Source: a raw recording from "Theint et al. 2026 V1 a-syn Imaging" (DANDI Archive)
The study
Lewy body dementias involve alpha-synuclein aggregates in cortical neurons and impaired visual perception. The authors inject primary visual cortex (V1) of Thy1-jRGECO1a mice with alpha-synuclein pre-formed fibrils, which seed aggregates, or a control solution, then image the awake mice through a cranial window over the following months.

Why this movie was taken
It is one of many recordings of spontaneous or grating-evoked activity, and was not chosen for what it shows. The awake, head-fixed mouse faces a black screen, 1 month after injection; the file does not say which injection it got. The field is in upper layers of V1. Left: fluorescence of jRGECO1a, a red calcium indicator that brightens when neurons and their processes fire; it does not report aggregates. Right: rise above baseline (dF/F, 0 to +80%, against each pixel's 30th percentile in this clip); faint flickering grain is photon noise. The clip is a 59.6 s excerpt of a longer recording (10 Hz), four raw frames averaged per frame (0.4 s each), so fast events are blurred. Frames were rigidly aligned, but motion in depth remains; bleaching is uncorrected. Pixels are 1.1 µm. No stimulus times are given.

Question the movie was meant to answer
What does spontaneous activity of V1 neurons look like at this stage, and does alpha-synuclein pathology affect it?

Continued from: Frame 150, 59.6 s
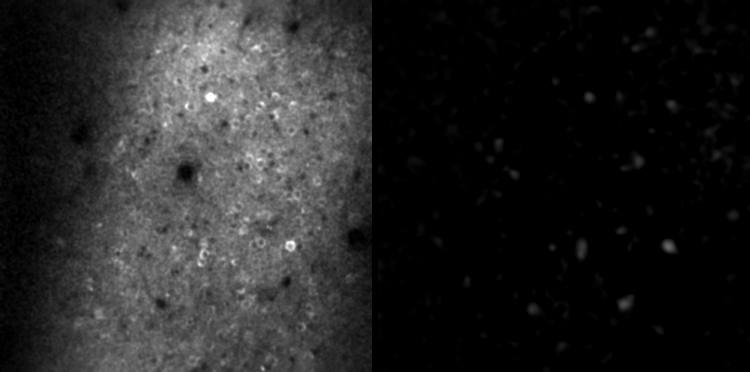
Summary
Upper-layer V1 neurons respond to recurrent, thalamic and arousal-related input. Spikes admit calcium, which brightens jRGECO1a and is then cleared, so each soma reports its recent firing. In V1 of anesthetized mice of these Thy1 lines the signal halved in about 0.11–0.18 s (PMC6181368). Over the minute, V1 alternated sparse firing with brief group events, the clearest near 3.6–4.8, 14.8–16.4, 23.2–24.8, 28.4, 31.2, 33.6–34.4, 38.8–40.0, 44.0, 45.6 (lower half only) and 49.6–50.4 s. Roughly ten to twenty somata took part, with changing membership, and most faded within about a second, leaving near silence (7.2, 27.6, 32.0, 38.0, 59.6 s). Some neurons also fired almost alone (17.6–18.0, 54.4 s). Neuropil rose and fell with the number of active somata (rank correlation about 0.7), which fits shared input. Its abrupt collapses (24.8, 35.2, 50.8, 58.8 s) came without unusual changes in the quiet anatomy, so they are probably mostly real ends of activity. Small depth shifts are likely at 14.8, 23.2–26.0, 32.4 and 53.2–54.0 s and may add to events there. No movement of the mouse is recorded, so an arousal cause is a guess.

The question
This movie answers the question partly. It shows what spontaneous activity looks like in this mouse: a few active cells at 0.0 s, broad but incomplete recruitment at 24.4, 34.0 and 50.4 s, and near silence at 32.0 and 59.6 s. The number of active somata varied about 2.5 times more than if cells were independent, so events are coordinated, yet each involved mostly different cells, and I saw no sustained field-wide synchrony. Two other mice one month after injection, also of unknown treatment, showed similar alternation, with variance ratios of about 1.7 and 2.4. Averaging over 0.4 s hides spike timing.

It does not answer whether alpha-synuclein pathology matters. The injection is unknown, aggregates are not visible, and there is no identified control or earlier time point. In another model, nine months after striatal fibril injection, somatosensory neurons were more active and more synchronous (PMC8643497), but one clip cannot test this. Normal-looking activity would not exclude an effect.

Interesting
1. The two adjacent somata below the central vessel were co-active at 39.2–40.0, 42.4 and 50.4 s, but at 34.0–34.8 s they took turns and the lower fired without its partner at 42.8–44.8 s. Over the clip their joint activity did not exceed chance (correlation about −0.06). Confidence in shared input or a connection is low; the case mainly shows that close neighbours are recruited separately. Test: correlations over the full 10 Hz recording after removing neuropil, then paired recording or single-cell optogenetic stimulation.

2. The neuron between the vessel and the dim flank fired in repeated bouts, some with group events (39.6 s), others in near silence (46.4, 54.4 s). Its correlation with the population was weak (about 0.2). It may be weakly coupled or intrinsically bursty. Confidence is high for repetition, low for cause. Test: population-coupling analysis with running and pupil records, then targeted patching.

3. The long-bright upper neuron switched over about a second between a bright state that saturates the picture (20.0–22.4, 59.6 s) and a dim hollow ring (19.2, 29.6, 52.0 s), not in step with the neuropil. Its "filled" look is brightness, not loss of nuclear exclusion. It could fire nearly continuously with pauses, over a high baseline from strong expression or from lysosomal jRGECO1a, which is bright and unresponsive (PMC4846379). Slight depth motion probably adds at 53.2–54.0 s. Confidence is high for the swings, low for cause. Test: z-stacks, repeat imaging, cell-attached recording, and phospho-synuclein staining matched to the cell.

